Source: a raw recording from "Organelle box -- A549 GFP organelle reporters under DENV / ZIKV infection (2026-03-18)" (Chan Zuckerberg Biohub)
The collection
Live A549 human lung adenocarcinoma cells, each well carrying one GFP-tagged organelle marker, are imaged in 3D every 6 hours on a spinning-disk confocal, uninfected or after dengue or Zika virus was added, to record organelles over the course of infection.

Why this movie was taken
It is one field of dengue well C3, one of 8 fields filmed there with this marker; Zika (well D3) and uninfected (well B3) fields serve for comparison. Nobody chose it for what it shows. Left: GFP-tagged VPS35, a marker for retromer / endosomes, as the archive's maximum projection, which may not span the whole cell depth; gamma 0.7, fixed contrast, brightest parts can saturate. Right: label-free phase, one plane. 0.353 µm per pixel. Only 4 frames, at 0, 6, 12 and 18 h after the first; filming began a few hours after virus was added, dose not given. No channel reports which cells are infected. Cells can move, divide or detach unseen between frames. No correction for bleaching, drift or focus.

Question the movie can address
Do the distribution and brightness of VPS35-GFP, and the shape and number of the cells, change over 18 h in a well given dengue virus, and if so how?

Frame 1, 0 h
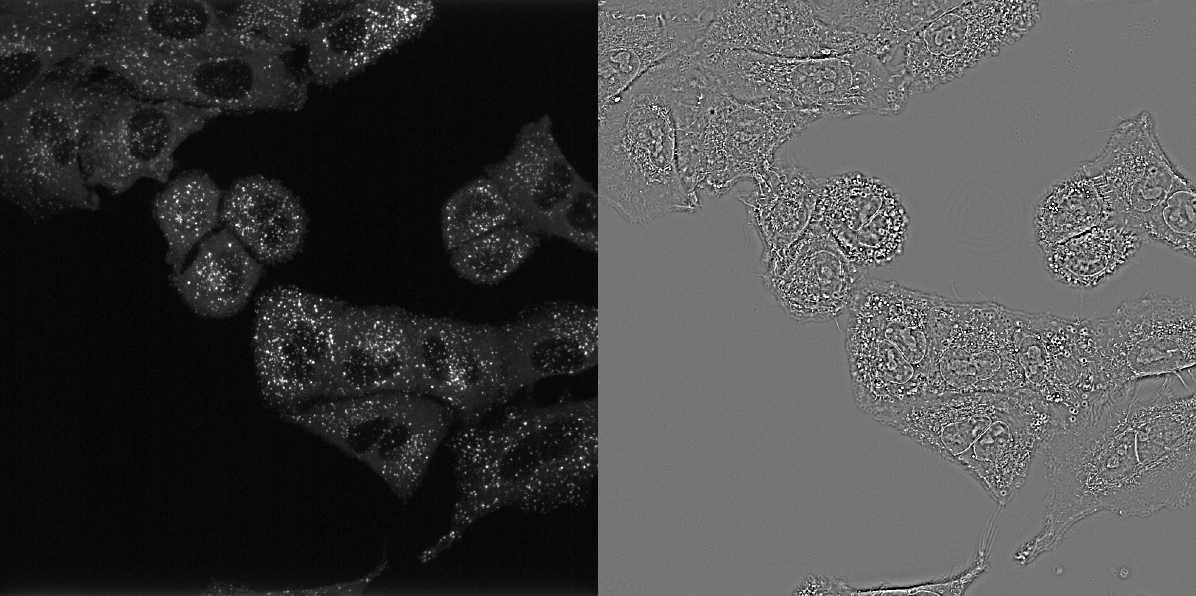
These A549 lung epithelial cells sort endosomal cargo with retromer, and VPS35-GFP tags its central scaffold subunit. VPS35 cycles between the cytosol and endosomes. From other work, Rab7 and SNX3 help recruit the complex to endosomal membranes (PMC6031384), where it rescues receptors from lysosomal breakdown and sends them to the Golgi or plasma membrane.

Both pools are visible here: a diffuse cytosolic haze, largely excluded from nuclei, and many separate puncta, most likely retromer-coated endosomes. Puncta overlying nuclei probably sit above or below them, flattened together by the projection.

Dengue virus is known to enter by endocytosis, fuse mainly from late endosomes (PMC2592694) and replicate on remodelled ER, so infection could disturb this traffic early through entry or later through membrane and stress changes. Filming began hours after virus was added, so this is not a pre-infection baseline, and nothing marks which cells are infected.

The cells look intact, growing in islands separated by bare substrate. They differ in retromer load: upper-island cells carry finer, mostly dimmer puncta, while the compact trio, the compact pair across the gap and the central island carry denser, brighter ones, gathered beside the nucleus in some. Crowding in thick cells may explain part of this, but the broad end cell of the central island is the densest of those compared, so shape alone cannot. Several cells, including that end cell, the wedge-shaped cell below it and the roundest of the trio, hold two nuclear profiles. None of this variation can yet be assigned to virus.

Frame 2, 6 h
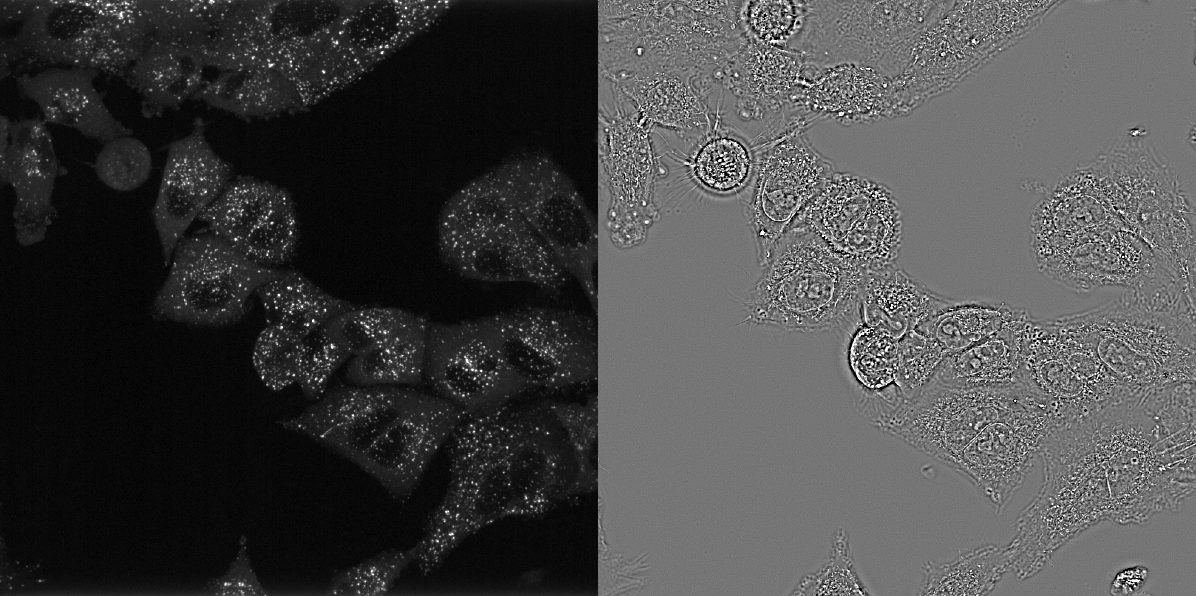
The cells are still sorting through retromer while they move, divide and round up. Most keep cytosolic VPS35 and separate puncta, with no field-wide loss or clumping. The dark border between the compact pair has gone, leaving two nuclei with no obvious boundary in a slightly broader outline. The daughters may have overlapped, or a division may have failed to finish. About as many puncta now lie slightly further apart and look dimmer, which fits a modest effect of thickness. Two of the trio have spread, with retromer endosomes beside or over their nuclei; the third stays compact.

The upper island has pulled back and opened gaps. Where broad cells lay, narrower cells gather puncta near the nucleus, beside a sphere about 20 µm across held by retraction fibres. Its VPS35 is mostly diffuse with only faint puncta. This is probably mitotic rounding, but similar spheres in an uninfected field have clearer puncta in some cases, so rounding alone does not explain the loss; early death, or endosomes outside the projected depth, could contribute.

In the central island, the middle cell's territory held one large nuclear profile and now holds two nuclei separated by a partial cleft, probably a recent division. The partly rounded end cell keeps bright puncta. None of this can be assigned to dengue.

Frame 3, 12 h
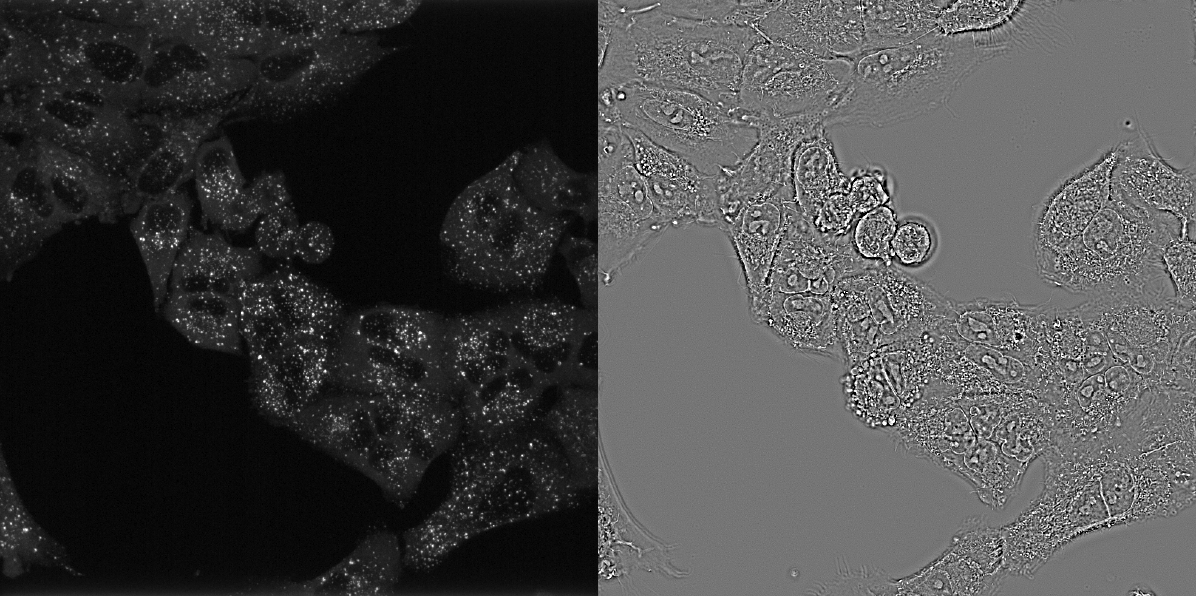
Nuclei are multiplying, in several places without visible new cell borders, while most cells keep their retromer endosomes. The wedge-shaped cell showed two nuclear profiles and now shows about four inside a similar outline, with puncta scattered among them. The middle cell's two nuclei have lost the cleft between them. Both nuclei of a binucleate cell dividing together, with cytokinesis unfinished, would fit, but overlapping daughters without membrane labels could look the same. Nuclear clusters without clear borders also occur in uninfected fields, so they need not reflect dengue.

The third, compact trio cell, which showed two nuclear profiles, has been replaced by a cluster of about four small round bodies holding distinct VPS35 puncta. They are probably its daughters, although early death or loosening is possible. The trio's lower cell now has two nuclei facing each other where one sat, probably after another division.

The upper island has re-spread to meet the central one, and its broad cells carry sparse, fine puncta. The diffuse sphere is gone and spread cells with puncta occupy its area. This favours completed mitosis with retromer back on endosomes, but the cell could have detached unseen. The central island's end cell stays broad yet densely punctate, so cells probably differ in VPS35 as well as thickness.

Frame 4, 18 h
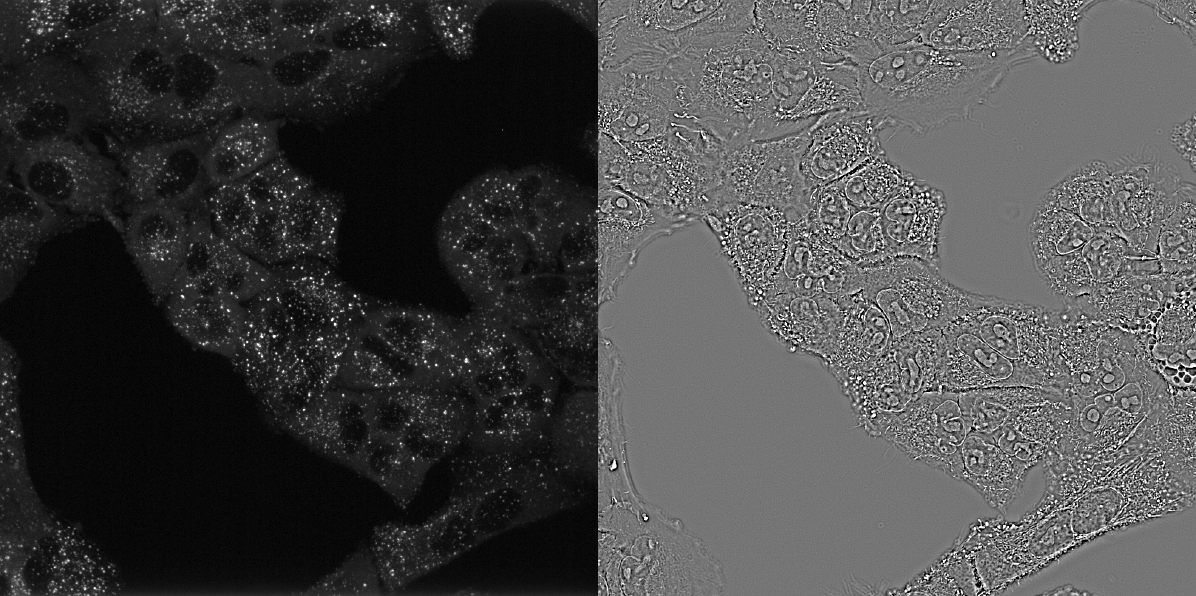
The cells are re-spreading and closing gaps while retromer stays on endosomes. A flattened group with about four nuclei, no obvious borders between them and bright, scattered VPS35 puncta has replaced the small round bodies. If these are the same cells, early death becomes unlikely and division followed by re-spreading more likely, though 6 h gaps prevent certain tracking. The rounded territory across the gap also gains nuclei, from about two to at least four, and its island now touches the central one, probably through spreading and division. The wedge keeps its nuclear cluster.

A narrow, tapered cell where the upper and central islands meet has broadened, and its puncta remain gathered beside the nucleus, where endosomes commonly collect around the microtubule-organising centre. Most upper-island cells keep finer, dimmer puncta.

At the far edge of the joined islands, one cell now shows large, round, vacuole-like bodies, roughly 1 to 2.5 µm across, with only fine, dim VPS35 puncta and no obvious bright coat. Another field of this dengue well holds a similar cell at this time, and none was seen in three uninfected fields. Zika is reported to swell ER into vacuoles (PMC6971992), so infection is possible, but stress or swollen endolysosomes could also explain two unmarked cells. Over 18 h, the field shows growth without a clear retromer collapse.

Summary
Retromer, scaffolded by VPS35, cycles between cytosol and endosomes. From other work, it retrieves cargo from degradation and returns it to the Golgi or plasma membrane. Here, A549 cells kept both a cytosolic VPS35 pool and separate endosomal puncta while the culture grew. At 0 h, upper-island cells held finer puncta, and compact cells and the central island denser ones; the broad central end cell was among the densest, so thickness explains only part of the contrast. By 6 h, the upper island had pulled back, the border within the compact pair had gone, and one sphere on retraction fibres held mostly diffuse VPS35, probably in mitosis. At 12 h, the sphere had gone, the wedge-shaped cell's two nuclear profiles had become about four, and about four small round bodies replaced a compact cell with two nuclear profiles. By 18 h, a flat group with about four nuclei occupied their place and the islands had joined. Retromer endosomes persisted throughout, with no field-wide collapse or clumping.

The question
Partly. Between 0 and 18 h, cells went from covering about 42% to 57% of the field and gained nuclei; 6 and 12 h show transient rounding. VPS35 kept its punctate and cytosolic pattern. Mean signal per covered area fell by about 22% and puncta density by about 17%, while total signal rose by about 6%, so spreading the same pool over more area could explain much of it. Two other dengue fields fell 16 to 20% in signal and 9 to 18% in puncta density; three uninfected fields changed by −1 to −15% and −3 to +10%. That hint cannot be assigned to dengue: each condition is one well, fields are not independent, and bleaching and focus are uncorrected. Rounding, spreading and nuclear clusters also occur without virus. Infected cells are unmarked, and 0 h is not pre-infection.

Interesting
1. The 6 h sphere had almost no bright VPS35 puncta, whereas a partly rounded neighbour kept them, as did some spheres in an uninfected field. RAB5 endosomes remain as vesicles on the spindle in mitosis (PMC6163544), so retromer release, a brief mitotic stage, early death or endosomes outside the projection are all possible. Low confidence. Test: full-depth stacks every few minutes with DNA and endosome markers.

2. Nuclei multiply without obvious borders between them: about two become four in the wedge and where a compact trio cell sat, and at least four across the gap. Failed cytokinesis in already binucleate cells, or tightly packed daughters, could explain this. Uninfected fields show similar clusters, so it is probably a feature of these cells rather than dengue. The clustering is fairly clear; its cause is not. Test: membrane and DNA labels with frequent imaging.

3. Vacuole-like bodies fill a cell at the edge of the joined islands at 18 h, without an obvious VPS35 coat. Another field of the dengue well has a similar cell at 18 h, not evident at 12 h; none was seen in three uninfected fields. Dilated ER, swollen endolysosomes, stress or infection are possible. Low confidence, from two cells. Test: ER, LAMP1, Rab7 and dengue NS3 or dsRNA staining, counting vacuolated cells in all wells.

